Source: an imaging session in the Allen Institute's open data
# Seven pictures keep the VIP cells quiet, and the eighth rouses nearly half of them

VIP interneurons of the visual cortex are known as cells that switch on when a mouse runs or becomes alert. The 18 recorded here did so, but what was on the screen decided how much. Through an hour of flashed, familiar pictures most of them were nearly silent. One picture of the eight was an exception: almost whenever it was being repeated, the population settled at a higher level, and every cell with a clear preference preferred that same picture. When the flashing stopped, the cells came alive within seconds. During a film they burst at a few scenes, provided the mouse was running, and faded after them even when she kept running.

A slower change ran underneath. The best-known signal of these cells in this task, a rise when an expected picture fails to appear, was almost absent for the first twenty minutes and grew over the rest of the hour.

## The circuit and the experiment

VIP cells are inhibitory neurons named for the vasoactive intestinal peptide they make. Other work has shown that they mainly inhibit somatostatin (SST) interneurons, which in turn inhibit pyramidal cells. Active VIP cells can therefore loosen the restraint on the cortex. SST cells also inhibit VIP cells, so the two form a seesaw. Running favours the VIP side, while large, high-contrast patterns drive SST cells and suppress VIP cells (Millman and colleagues, eLife, 2020). In the task used here, familiar pictures suppress VIP cells, whose activity ramps up between pictures and further when one is omitted (Garrett and colleagues, eLife, 2020).

The cells lay 175 µm deep, in layer 2/3 of primary visual cortex, in a female mouse 139 days old. They made the calcium indicator GCaMP6f and were imaged 31 times a second. The mouse was head-fixed on a disc and free to run. A natural picture flashed for 250 ms every 750 ms, and the mouse earned water by licking when the picture changed. She had met these eight pictures in 15 earlier sessions, but omitted flashes in only one. Five minutes of grey screen preceded the task and five followed it. Ten showings of a 30-second film ended the session.

This mouse was impatient. She licked in bouts about every 3.8 seconds, and early licks aborted 886 of 970 trials. She caught 56 of 70 scored changes, but much of that came from rhythm. Once three seconds had passed since her last lick, she licked at 78% of changed pictures and also at 56% of unchanged ones. Because early licks postpone the change, each picture repeated for an unusually long block, with a median of 42 seconds. Those blocks reveal the steady level at which each picture holds the circuit.

"Activity" below is the percentage rise in fluorescence over a slowly varying resting level, with the surrounding background subtracted, averaged across cells unless stated otherwise. A silent cell reads about 1%, and the measure understates changes in dim cells. "Events" are detected calcium transients, which miss sparse spiking. A trace of screen light in the recording confirmed that stimulus and imaging times agreed to about 50 ms throughout the task.

## 1. The picture stream holds the population down

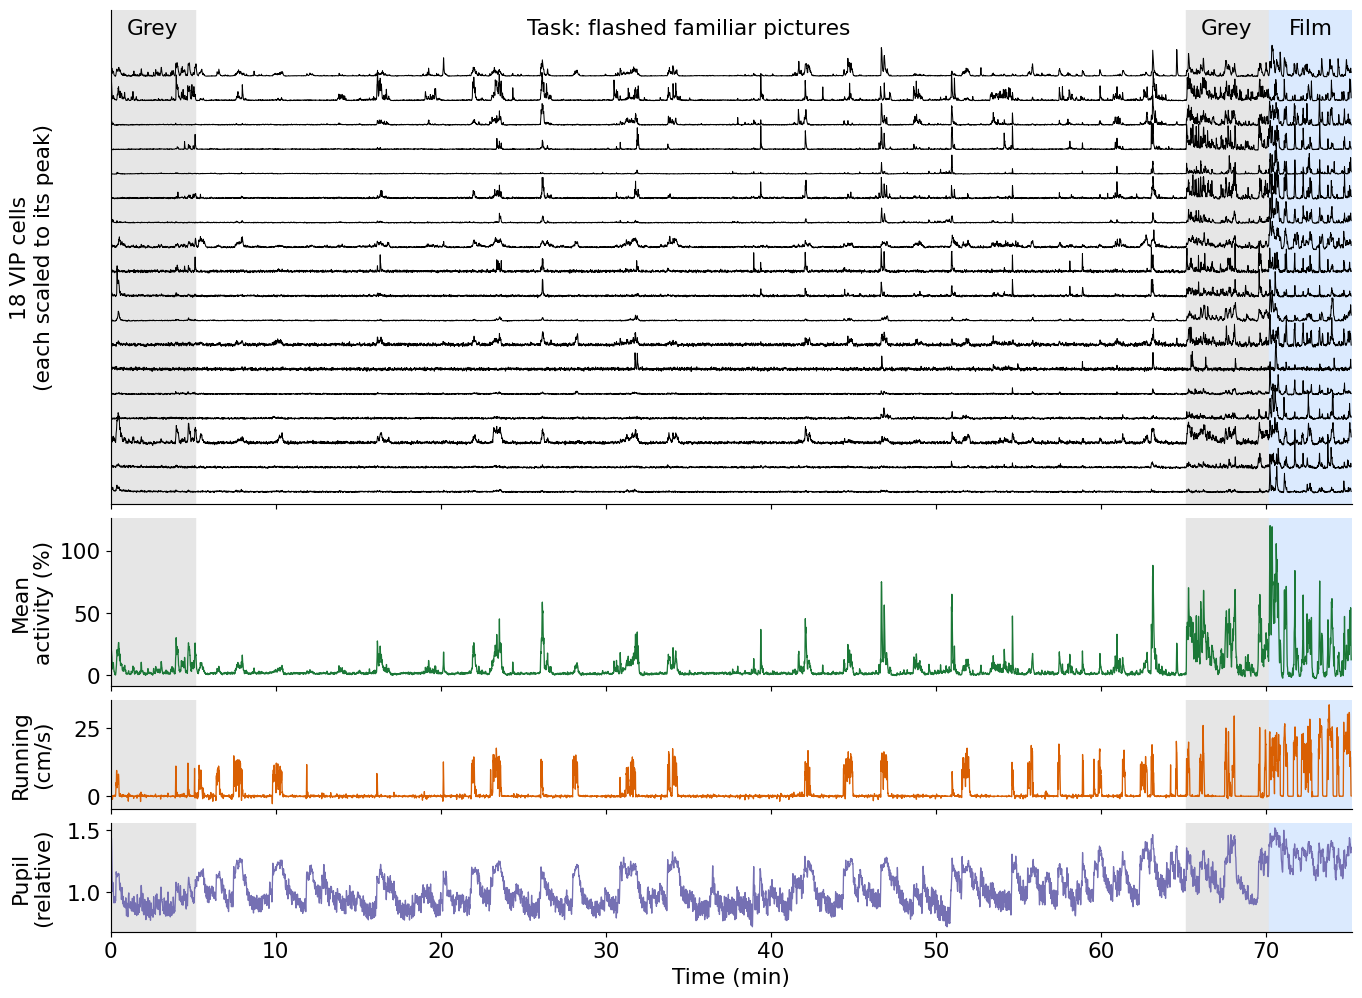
The cells produced on average 2.0 events per minute during the task, against 4.5 on the grey screen before it, 14.0 on the grey screen after it and 22.7 during the film. All 18 were more active in each of the last two periods than in the task. The mouse also ran more, for 58% of the film against 11% of the task, but during running alone the task still came last, with 10 events per minute against 27 to 37. Each flash left a mark: event activity 120 to 350 ms after picture onset was about half that in the last 250 ms of the grey gap.

Running still worked. All 18 cells correlated with speed during the task, two of them only faintly, with a median correlation of 0.30, and mean activity rose from 2.1% at rest to 11.7% during running. But a typical running bout among the pictures raised activity to only 10% (32 bouts), compared with 17% on the first grey screen (three bouts) and 36% on the second (ten bouts). At comparable speeds and pupil sizes, activity was 11% in the task, 18% on the first grey screen and 34% on the second, although the grey-screen samples last only 7 and 24 seconds.

The release at the end of the task was abrupt. Activity averaged 1.9% in the last minute of pictures and 31% in the first minute of grey. The mouse broke into a run, but counting only moments when she was still, activity went from 0.5% to 28%, with almost the same pupil size. She also kept her licking rhythm, making 15 bouts in each of the two minutes, so she had not simply stopped trying. Slow drift of the microscope cannot make such a step.

The likely mechanism is that each picture recruits inhibition, perhaps from SST cells, that outlasts the half-second gap. Steady suppression cannot be the whole account, however. The first grey screen exceeded the task in only 12 of 18 cells, and the late surge had faded to 4% about four minutes after the task, as the mouse sat still and her pupil narrowed. Part of the surge may be a rebound, or a reaction to the pictures disappearing.

## 2. One picture sets a higher level, and the selective cells agree on which

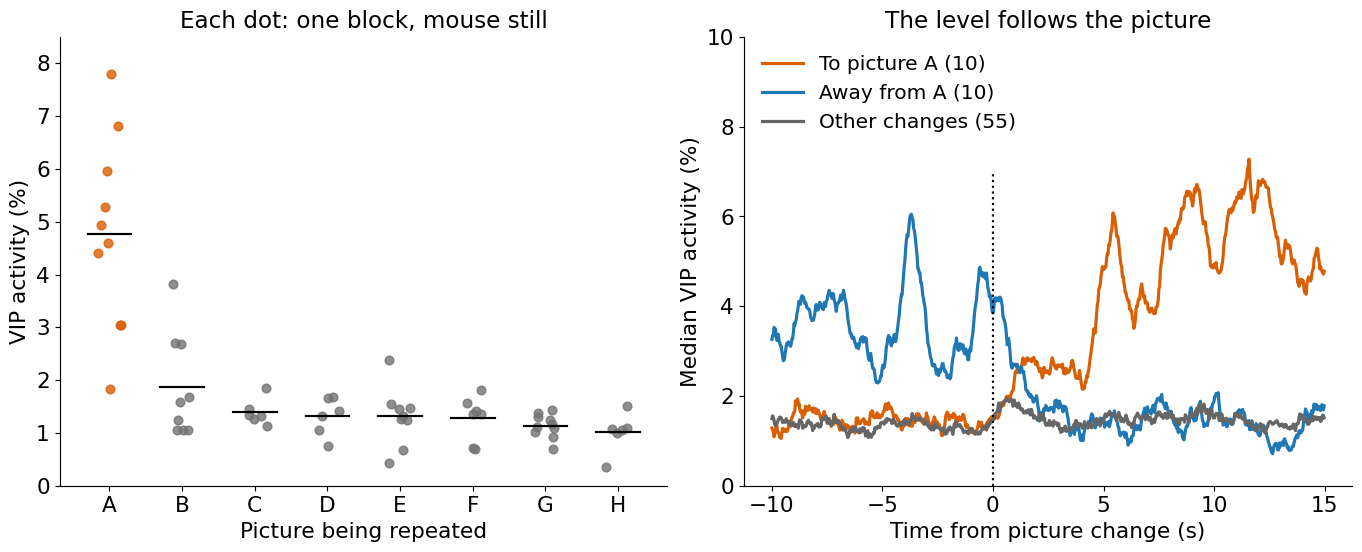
With the mouse still, seven pictures held the population between 1.0% and 1.9%, with a mean of 1.3%. The remaining one, here called picture A, held it at 4.8%. This comparison covers 63 blocks, ten of them of picture A, and shuffling picture labels among blocks almost never gave so large a difference (p < 0.001). Picture A came first in each half of the session taken separately, although its very first block showed little effect.

Eight of the 18 cells distinguished the pictures reliably, and all eight preferred A. Three cells supplied 70% of the difference. The most selective sat at 27% during A and 2% during the others. Without that cell the population still showed the effect, 3.5% against 1.3%. Pupil size, licking and brain movement did not differ detectably among the pictures. The preference also appeared during running, 44% for A against 5% to 17% for the rest, although only three blocks of A contained running.

The signal had little flash-by-flash ripple, but it swelled and sank with the mouse's licking rhythm, from 3.7% just before a bout to 5.9% about a second after it began. After a change to A, activity rose modestly at first and reached its plateau at about five seconds, roughly when the mouse finished drinking. It then persisted, averaging 5.7% over the first twenty repeats and 4.3% beyond the fortieth. After a change away from A it fell back within about two seconds. The slowness of the indicator smooths this signal, but the most selective cell also produced events throughout the grey gaps and peaked at the instant the next picture arrived, too early to be responding to it. What these cells did on a blank screen thus depended on the picture that had come before.

Agreement among eight cells suggests a shared input. My guess is that picture A has little contrast in the part of the visual field that this patch of cortex sees, so that it recruits less inhibition or supplies the weak stimulation that VIP cells favour. The pictures were not available to check this, and calcium signals alone cannot separate less inhibition from more excitation. In either case, two equally familiar pictures can leave the same patch of cortex with quite different VIP activity for as long as they repeat.

## 3. The omission response emerges during the hour

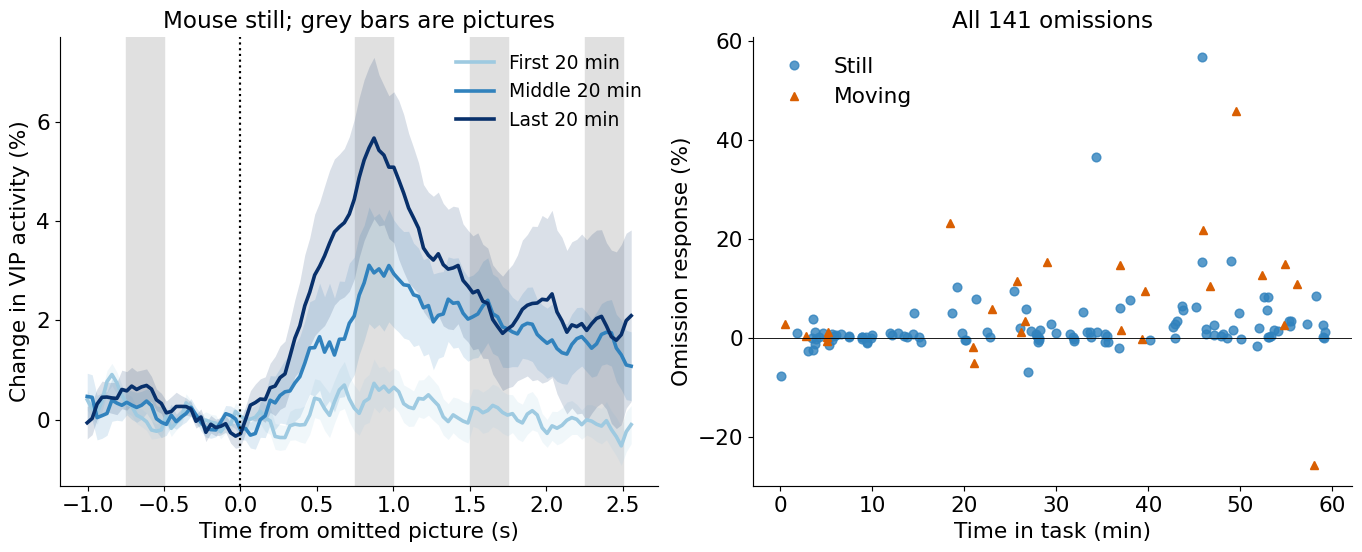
When a flash was left out, activity climbed through the lengthened gap and peaked 0.9 seconds after the missing onset, about 150 ms after the next picture appeared. Event activity was about six times that of an ordinary cycle. Seventeen of 18 cells showed a reliable average rise.

That average hides how rare a strong response was. Across 141 omissions the mean rise was 3.2%, but the median was 0.8%. Only 27% of omissions exceeded the level reached by the top twentieth of ordinary flashes, and the 14 largest supplied two thirds of the summed response. A single cell, the one most selective for picture A, supplied 39% of it. Omissions during running gave a larger rise than those at rest, 7.1% against 2.4%.

Time was the most consistent influence. With the mouse still, the rise averaged 0.5% in the first twenty minutes, 2.3% in the second and 4.4% in the third, from 40, 36 and 40 omissions. The medians were 0.3%, 0.7% and 2.1%, so a few giant responses do not account for the trend. Seventeen cells responded more in the last third than in the first. The rank correlation with time was 0.38 (p < 0.001), and it remained 0.41 after allowing for pupil size and picture identity. Beyond a few seconds, the interval since the previous omission had no clear effect.

The cells had not merely become easier to see. Their resting brightness drifted by up to a quarter, but the response grew both in those that dimmed and in those that brightened. Resting activity during ordinary flashes moved only from 2.0% to 2.4%, and activity in running bouts showed no trend. The growth may not be special to omissions, however: the level under picture A also rose, from 3.5% in the first third to 5.8% in the last (four blocks each).

Since this was only the mouse's second session with omissions, the circuit may have been learning about them. A simpler guess is that VIP excitability rose, or the inhibition following each picture wore off sooner, as the hour passed. That would matter little in a half-second gap and a great deal in a longer one, and it would also explain why the second grey screen was so much livelier than the first. The mouse was also starting to run more often, and was presumably less thirsty. One session cannot separate these causes, and nothing here requires the cells to be computing a prediction error.

## 4. During the film, the scene and the running both matter

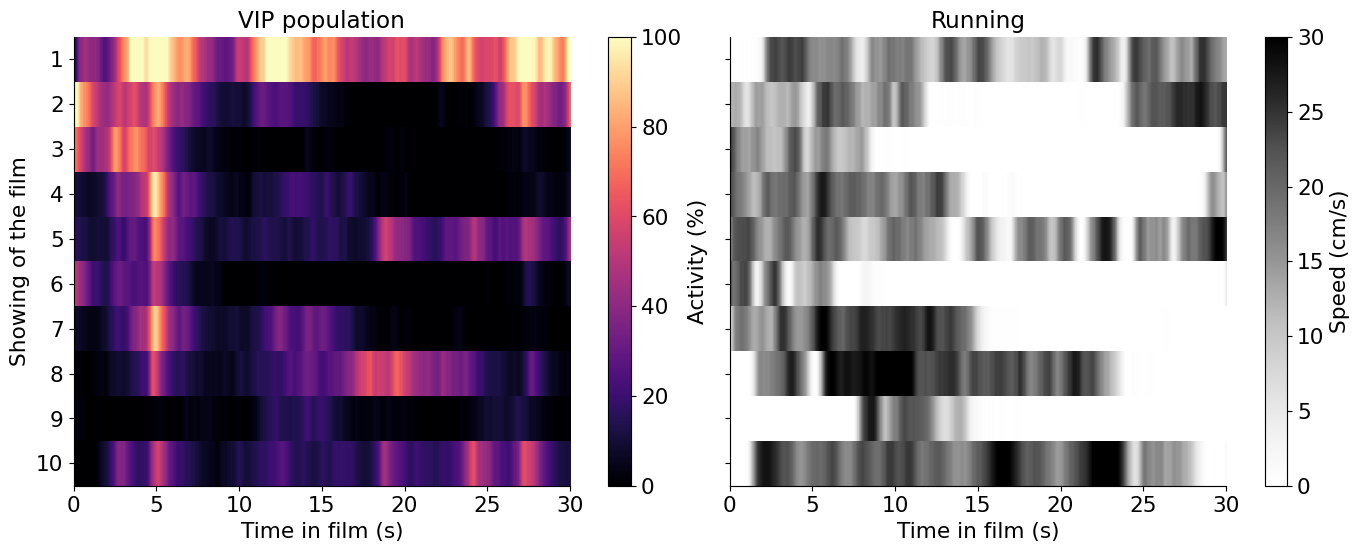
Seventeen of 18 cells followed the film reliably from showing to showing, even after allowing for running, pupil size and brain movement. The median correlation between showings was 0.29. Thirteen reached their average peak between 4.6 and 5.3 seconds into the clip, partly because the mouse was nearly always running then. Counting only running, nine peaked there, and the population burst again near 19 and 27 seconds.

In seven showings the mouse ran both at the five-second mark and in the stretch from 8 to 10.5 seconds. Activity averaged 73% in the first window and 13% in the second, at much the same speed (17 and 20 cm/s). Running was therefore not enough to keep the cells active. Nor was the scene enough. On the ninth showing she sat still through the five-second mark, with a narrower pupil, and activity there was 2%, compared with 46% to 121% on the other nine. The two later bursts averaged 50% and 68% when she ran through them (four showings each), against 1% and 8% otherwise. One cell had its own favourite moment, near 12 seconds, and it too failed on just the two showings in which she had already stopped.

In showings held out from the fit, running alone predicted 35% of the variation in population activity, time in the film alone about 10%, and the two together about half. Adding the two influences worked about as well as multiplying them, so a strict gate is suggested by the failed showings but is not established. The film also seemed to steer the mouse, who ran for 83% of its first ten seconds and 39% of its last ten.

The first showing stood apart. During running, activity averaged 73% on that pass and 27% on later ones, and all 18 cells declined. She ran no faster on the first pass, though her pupil was 7% wider. Adaptation, fading novelty and falling arousal could each contribute.

A plausible mechanism is that movement supplies a broad permissive input and vision shapes what comes of it. Cholinergic axons in visual cortex are a candidate for the first part, since they signal locomotion in a nearly on-or-off manner (Yogesh and Keller, eLife, 2024). That would fit the finding that, among the task's running bouts, faster bouts gave no more VIP activity than slower ones (rank correlation 0.07), although they spanned only 5 to 13 cm/s.

## 5. Cells that look silent in the task are not unresponsive cells

Events in the task were shared very unequally. Two cells produced 60% of them, and four produced 81%. Ten cells produced 30 events or fewer in the whole hour, and their omission responses were detectable only by averaging.

Those same ten cells produced 112 events between them in sixty minutes of task and 458 in five minutes of film. The rate was about fifty times higher, or fourteen times when only running is compared. No cell was unresponsive to everything: the only one without an omission response barely followed running in the task, yet produced clear events in the film.

The quiet cells need not have higher firing thresholds. They were typically a quarter as bright as the others, so weak firing was easily missed, and their fluorescence did rise with running in the task. That rise was 4.5 times larger in the film, against three times for the other eight cells, a difference well within the spread among cells. They probably share the drive of their neighbours and yield detectable events only when it is strong.

## 6. Water does little

Reward rapidly activates most VIP cells across the cortex in mice that are first learning an auditory task (Szadai and colleagues, eLife, 2022). Here, 61 rewards raised activity by only about 0.3 percentage points over the next two seconds, a tenth of the mean omission response and no more than followed unrewarded licking. Event activity during that time was no higher than at rest. Picture changes gave a small average rise, but it cannot be separated from the licking that accompanied them. After long training, predictable water may no longer recruit these cells, or the pictures may suppress the response.

Licking left two different traces. At each unrewarded bout the brain shifted by about 3 µm, and some cells brightened while others dimmed, by up to about 4%, with the same brief time course. That is probably a movement artefact. A slower rise of 1.5% to 3% remained clear in three cells a second later, after the brain had largely returned and while the pupil was about 10% wider. These cells may follow the small wave of arousal that accompanied each of the mouse's guesses.

## 7. Similarity depends little on distance

Pairs of cells lay 23 to 366 µm apart. Their median correlation, on a timescale of a second, was 0.40 in the task and 0.58 in the film. In the task, pairs closer than 100 µm correlated at 0.45 and pairs beyond 250 µm at 0.37, a difference that shuffled positions could produce (p = 0.10). The film showed still less dependence on distance.

On the grey screen after the task the decline with distance was statistically reliable, from 0.52 for near pairs to 0.42 for distant ones, and the first grey screen leaned the same way. It was not detectably steeper than in the task, however. Inputs that span the whole patch probably dominate these cells, with at most a weak local component. A single plane says nothing about depth.

## What this suggests about the circuit

In this one mouse, VIP cells acted largely as a group, and their level varied with three things: whether the animal was moving, what she was looking at, and how long she had been at the task. The same running could come with almost no activity or with a large burst. If these cells inhibit SST cells as they do elsewhere, the disinhibition that accompanies arousal would be granted scene by scene, and perhaps patch by patch across the visual map. That last step is an inference, because neither SST cells nor pyramidal cells were recorded.

